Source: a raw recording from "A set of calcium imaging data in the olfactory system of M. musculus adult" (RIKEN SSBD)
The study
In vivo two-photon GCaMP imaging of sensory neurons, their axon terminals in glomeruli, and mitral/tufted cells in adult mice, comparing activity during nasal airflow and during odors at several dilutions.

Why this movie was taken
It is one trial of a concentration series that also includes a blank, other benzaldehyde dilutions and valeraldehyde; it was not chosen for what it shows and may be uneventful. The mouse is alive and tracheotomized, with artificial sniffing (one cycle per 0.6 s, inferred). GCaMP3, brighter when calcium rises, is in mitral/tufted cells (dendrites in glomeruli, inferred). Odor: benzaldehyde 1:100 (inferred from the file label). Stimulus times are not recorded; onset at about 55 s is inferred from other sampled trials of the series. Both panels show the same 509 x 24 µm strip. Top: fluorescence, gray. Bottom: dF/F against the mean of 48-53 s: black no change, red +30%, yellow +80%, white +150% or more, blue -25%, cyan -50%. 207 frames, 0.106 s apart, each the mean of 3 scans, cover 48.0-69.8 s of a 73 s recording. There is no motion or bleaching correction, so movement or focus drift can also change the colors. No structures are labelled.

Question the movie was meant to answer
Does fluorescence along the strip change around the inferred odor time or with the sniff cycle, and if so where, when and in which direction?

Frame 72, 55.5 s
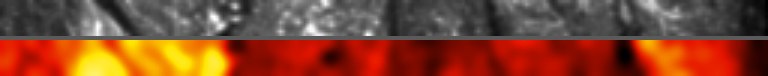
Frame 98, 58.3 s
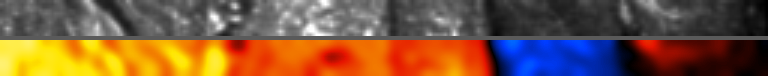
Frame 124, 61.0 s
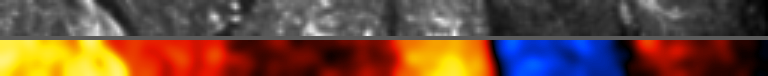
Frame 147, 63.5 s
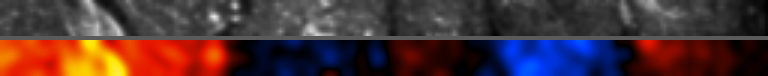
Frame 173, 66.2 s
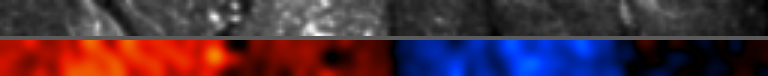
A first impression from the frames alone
One glomerulus goes from excitation to a surge, a collapse and then lasting suppression around the probable odor end. Seen: the nearer neighbor's mitral/tufted signal climbs after 55.5 s and pulses to about 65-80%. It surges to about 85% near 61.7 s, falls to about 20% by 62.3 s, crosses its pre-odor mean near 64 s and settles about 15-17% down with almost no sniff rhythm. The adjoining tuft keeps pulsing beyond a sharp border throughout. Inference: a single odor reverses the sign of the response in the same dendrites within about 3 s. Candidates are adapted receptor terminals giving less drive than before the odor, presynaptic inhibition of those terminals, a long afterhyperpolarization, or persistent interneuron inhibition. The loss of rhythm as well as level suggests that the sniff input no longer gets through.

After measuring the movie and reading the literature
One glomerulus goes quiet after its odor ends
In one mouse, one relay station of the smell system that an odor had strongly excited fell below its normal activity and lost about half or more of its sniff rhythm for seconds afterwards in two of four odor trials (less in the other two), while a neighbor kept following the sniffs.

First, what could not be tested: there is no repeat at the same dilution, no imaging of sensory terminals, no block of inhibition, no stimulus record and no recording beyond 69.8 s. The cause is therefore inference.

The observation holds. In benzaldehyde 1:100 the territory beside the punctate tuft is excited from about 55.5 s, averages +54% at 57-61 s, peaks at +86% at 61.67 s, is at +18% by 62.3 s, crosses its pre-odor mean near 64 s and reaches -17% at 67-69.9 s. Its 0.6 s sniff rhythm falls by about 80%, also when divided by the current mean, but stays above noise. 'No longer gets through' is too strong. The adjoining tuft keeps pulsing, so sniffing did not stop. Movement, saturation and repeated frames do not explain it, and averaging three scans affects before and after equally.

Across four odor trials in this one mouse, the territory was excited in four and ended clearly suppressed in three (-28%, -27%, -20% in the gray panel). Rhythm loss was about half or more in two and partial in the other two. Benzaldehyde 1:300 ended at -7%, like the blank at -6%. The blank itself dips briefly to about -12% here, and it strongly suppresses the tuft at 55-61 s with a rebound near 61.3 s, so it is not a neutral stimulus. The surge appears only with benzaldehyde, weakly in the 1:300 trial.

It is a property of this glomerulus and does not generalize: of 15 glomerulus-trials with strong excitation, three ended suppressed, all in this territory. Another strongly excited area, A1, had a larger sniff rhythm after odor in four of four odor trials.

In three trials the suppressed level is nearly the same (0.111-0.116), just under the pre-odor troughs. This looks like ongoing activity being silenced, but adaptation and inhibition would both reach that floor. I favor receptor-neuron adaptation at about 40%. Persistent inhibition is close, at about 30%: in valeraldehyde 1:8100 the A1 signal decays as this territory recovers.

Suppression through lost excitatory drive (PMC8059884), peripheral adaptation (PMC4585128) and airflow dependence of the bulb rhythm (PMC3027679) are known. A lasting, glomerulus-specific rhythm loss after odor was not in the passages I read. The probable source, Iwata et al. 2017, could not be read, and its Fig 6/S6 may show it. Repeating the trial while imaging the terminals, with and without inhibition blocked, and recording for 30 s or more, would decide.

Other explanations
1. Persistent inhibition in the bulb (lateral or presynaptic), about 30%. For: A1 keeps an elevated rhythm in 4 of 4 odor trials; in Val 1:8100 A1 decays from +33% to about +4% as C recovers from -25% to -14%, a parallel time course. I withdraw my earlier argument that this trial lacks an active visible neighbor. Against: no inhibition was measured, and B beside C is not suppressed in the Bz trials; off-strip glomeruli unseen.
2. Residual odor or solvent blocking this receptor, about 15%. For: A0/A1 stay raised after several odor trials. Against: the same odors excite C.
3. Mitral/tufted afterhyperpolarization or indicator undershoot, about 10%. Against: lasts up to 8 s, and A0 and A1, equally excited, do not show it at that size.
4. Bleaching, focus or motion, about 5%. C in the blank falls 6% overall, with a brief 3-sniff minimum near -12 to -13%, so a small part of the depth may be drift; it does not explain -20 to -28%.
All probabilities are judgment.

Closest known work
Nearest, opened (passages): PMC8059884. Same: overt mitral/tufted suppression often goes with glutamate falling below baseline, possibly by OSN adaptation, receptor inhibition or loss of external tufted drive. Differs: suppression measured from odor onset to 0.5 s after odor; passages read do not describe lasting post-odor rhythm loss. Left as possibly new: seconds-long, glomerulus-specific loss of the airflow rhythm after the odor, in one glomerulus.
PMC4585128 (opened): after 30 s odor, responses to later pulses fall to about 70% at 1 min, nerve stimulation unaffected. Same: peripheral adaptation. Differs: tests later odor pulses, not ongoing airflow activity.
PMC3027679 (opened): stopping nasal airflow abolishes the slow respiratory LFP rhythm in rat bulb. Same: airflow as source of rhythm. Differs: not a post-odor loss in the passages read.
PMC7378796 (opened): baseline sniff-locking of sensory and mitral/tufted signals.
PMC3578271 (opened): OFF and inhibited juxtaglomerular cells; OFF cells are excited at odor end.
PMC11908152 (opened): concentration-dependent suppression in mitral/tufted glomeruli.
PMC7335155 (opened): antagonism in OSNs, relevant to rival 2.
Recalled lead, not opened: Patterson et al. 2013 PNAS on an odor 'afterimage'; not returned by search.

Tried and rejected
Focus or lateral movement, saturation or repeated frames, bleed from D, stopped sniffing: rejected as causes. Display: level confirmed in both panels; black point unknown, so gray percentages are inflated relative to the colors. Averaging: each frame is 3 scans and spans about 1/6 of a sniff, equally before and after, so it cannot create a rhythm loss. Excerpting: baseline is only 48-53 s and the clip ends at 69.8 s, so recovery and slow pre-odor drift are unseen. Single plane: axial shift cannot be fully excluded. Rejected claims of my own: 'more excitation gives more suppression' as a general rule, 'no active visible neighbor in Val 1:8100', surge as a general offset burst, first cross-movie alignment with wrong sign (redone). Mouse1_8 not available.

